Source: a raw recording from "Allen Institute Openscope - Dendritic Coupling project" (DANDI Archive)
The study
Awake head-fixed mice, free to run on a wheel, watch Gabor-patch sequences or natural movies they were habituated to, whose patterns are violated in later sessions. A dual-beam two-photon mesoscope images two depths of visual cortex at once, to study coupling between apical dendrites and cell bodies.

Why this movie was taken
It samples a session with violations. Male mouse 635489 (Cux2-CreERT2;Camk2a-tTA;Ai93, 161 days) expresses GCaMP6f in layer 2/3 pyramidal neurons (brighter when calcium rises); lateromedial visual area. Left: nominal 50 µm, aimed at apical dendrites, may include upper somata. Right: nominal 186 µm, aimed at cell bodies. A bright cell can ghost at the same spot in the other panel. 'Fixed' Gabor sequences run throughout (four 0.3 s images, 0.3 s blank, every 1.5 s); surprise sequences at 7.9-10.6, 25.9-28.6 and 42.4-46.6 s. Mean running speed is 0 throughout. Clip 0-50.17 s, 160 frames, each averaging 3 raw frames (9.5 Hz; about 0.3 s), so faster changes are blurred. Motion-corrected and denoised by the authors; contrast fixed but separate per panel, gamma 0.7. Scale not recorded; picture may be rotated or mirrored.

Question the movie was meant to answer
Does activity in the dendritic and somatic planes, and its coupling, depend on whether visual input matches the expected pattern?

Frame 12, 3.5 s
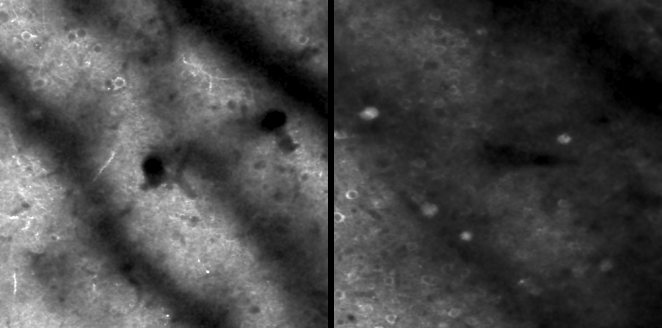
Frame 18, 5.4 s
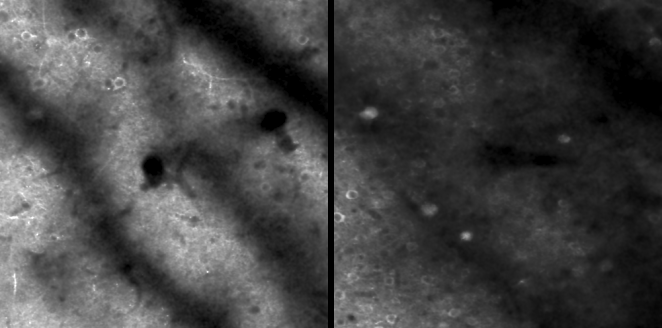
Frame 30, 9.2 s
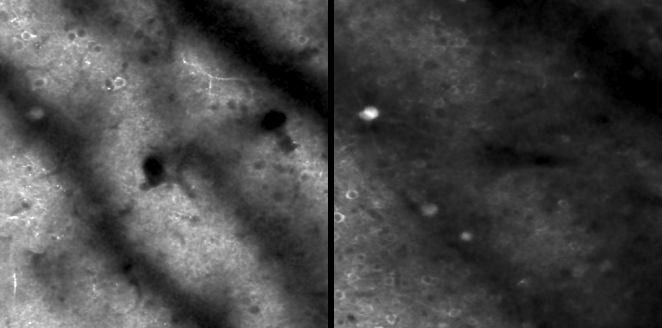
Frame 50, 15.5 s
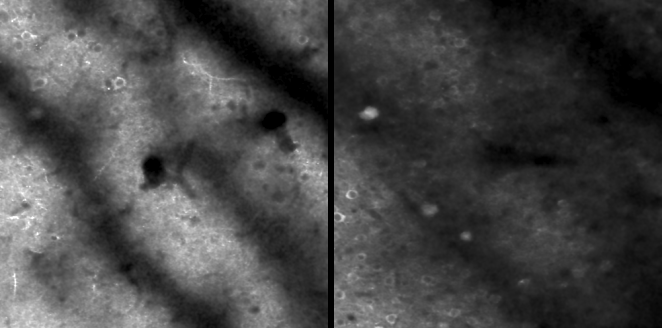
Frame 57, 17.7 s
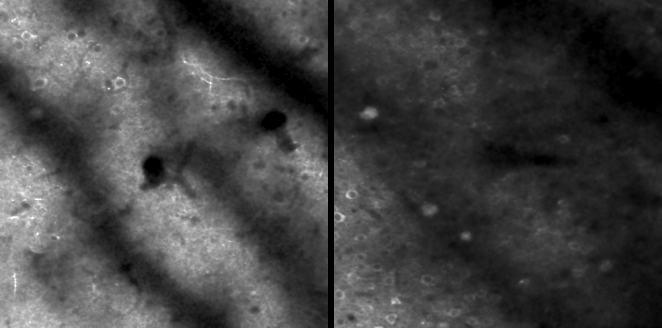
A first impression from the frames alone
A sparse ring-shaped neuron seems to fire at nearly the same phase of the 1.5 s sequence each time. The surprise onsets (7.9, 25.9, 42.4 s) fit one 1.5 s grid. The notes place this soma's transients near 1.9, 24.5, 29.0, 33.4, 42.5 and 48.5 s, and the sheets show the same place bright at 17.0 and 19.9 s. All eight fall within about 0.2 s after a sequence onset on that grid, and the cell is faint or dim at other sampled phases (2.8, 17.7, 43.2 s). The notes treated deep activity as staggered and did not test this phase. GCaMP6f lags spikes, so the drive would probably be the fourth image, the blank (an offset response) or anticipation of the sequence start, not the first image itself. The cell fires on few cycles, so it would be a precise but unreliable responder. I compared several cells, times are good only to about 0.3 s, and the faint rise from 40.4 s starts at another phase, so this is a strong lead, not proof.

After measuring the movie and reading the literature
A neuron firing at one sequence moment
One neuron in a mouse's visual cortex lit up on only about 10 of 33 repeats of a 1.5-second picture sequence, nearly always near the sequence's end, and in a short clip from the next day it was again locked to the sequence but about a third to half a second earlier.

The mouse sits still before a screen on which four Gabor images and a blank repeat every 1.5 s. The first reader thought one deep cell body flared at one moment of that cycle. It does. The cell is a single isolated soma, and 8 of 8 listed transients peak within -0.03 to +0.21 s of a sequence start. An automatic detector gives 9 of 9 events near that phase (VS 0.91, p=9e-5, 16 cells testable). Counting even small bumps, 10 of 12 peaks fall within 0.07-0.36 s, and the exception is one long burst near 40-42 s.

Could processing make this? Averaging three frames blurs timing to 0.3 s but adds no 1.5 s rhythm: unlocked firing simulated through the same averaging and detector reached VS 0.90 in 1 of 1,981 runs. The authors' denoising may smear neighbouring frames, not select a phase. A 50 s excerpt limits the sample, and the whole session may differ.

The critical test is the next day. Registration (r=0.94) finds the same soma, locked again (p=0.0017; 9 peaks, VS 0.88), though weaker if small bumps count (VS 0.59, p=0.011). Its phase is earlier by 0.34-0.49 s (permutation p<=8e-4): calcium onset moves from inside the blank (about 1.4 s) to about 1.05 s, inside the fourth image. The mouse ran that day and event times are good to 0.1 s; two days cannot give a cause. A natural-movie session showed a silent site, but the match is poor.

What is untested is the drive. Neither image identity nor orientation per cycle is available. The reader's list of fourth image, offset or anticipation stands, with anticipation demoted because the phase moved. In the predecessor V1 experiment Gabor positions changed daily and each sequence took one of four mean orientations (PMC10192216). If so here, an orientation-tuned cell would fire on about a quarter of cycles and could change phase between days; this one fired on 9-10 of 33. 'Unreliable' may be 'selective'. Two somata sharing its cycles fit this, but fail correction over 27 cells. Surprise made no detectable difference (1-2 of 7).

Locked cells are a minority: 3 of 16 here, 3 of 8, 0 of 25 and 0 of 6 in other mice, so the claim covers this cell only. Closest known: PMC10849505, V1 layer 2/3 cells preferring single elements or the gray interval. What remains new is one LM cell followed over two days. The observation is sound; the biology is ordinary until full-session traces are aligned to logged images.

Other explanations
1. Offset/blank response vs 2. late fourth-image response: two versions of the best explanation, not separable at 0.3 s sampling with event times to 0.1 s; about 40% each. For 1: main-movie onset 0.2 s into the blank. Against 1 as a fixed property: next-day onset (1.01-1.07 s) precedes the blank. Against 2: the 0.5 s delay. 3. Anticipation of the next sequence or an interval/time cell: fits the main movie's phase; the next-day shift and the silence on about 23 of 33 cycles weigh against; about 10%. 4. Chance: p 5e-5 to 3.3e-3 and a repeat on the next day; <2%. 5. Artefact of averaging, denoising, excerpting, neuropil or crosstalk: <2%. The shallow spot changes only about 4% as much and follows the deep cell, as a ghost would. 6. Arousal or running: recorded running was 0 in the main movie; pupil unavailable; <3% for the main movie.

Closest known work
Nearest: PMC10849505 (opened, passages): mouse V1 layer 2/3, four-element sequences then gray; cells selective for one element, gray-responsive cells, a subpopulation active about 300 ms after gray onset, another ramping to the gray's end, present before training. It covers the phase seen here. Differs: V1, 800 ms gray, cells not tracked across days. PMC10192216 (opened, passages): nearly the same 1.5 s A-B-C-D-gray Gabor design, V1, per-sequence traces of responsive somata plotted. PMC10860604 (opened, passages): same stimuli, ROIs tracked over days, responses to violations; V1. Left as new: one LM cell, sparse across cycles, locked on two days at different phases. That is a descriptive example, not a new phenomenon.

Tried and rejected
Chance (Rayleigh, interval jitter, five thresholds, eight wrong periods, period scan, uniform-frame null, simulated unlocked firing). Neighbour mixing and ghost. Common phase across the deep plane: absent (VS 0.08, 223 events). Surprise effect: none detectable with 1-2 of 7 violating and 8 of about 26 regular sequences; far too few to exclude one. Measurements that went against the reading: minamp 0.2 splits the 42 s burst and VS falls to 0.72 (p=0.003); small-bump sets give 0.72 and, next day, 0.59 (p=0.011); 4.5 s spectral peak nearly as high; next-day cell at wrong periods reaches only p=0.16, but another bursting cell reached p=0.0008 at a wrong period, so single p values near 0.001 in that movie are weak; co-firing uncorrected. Not run because not in the files: full-session trace, logged image/orientation per cycle, pupil, control sequences.

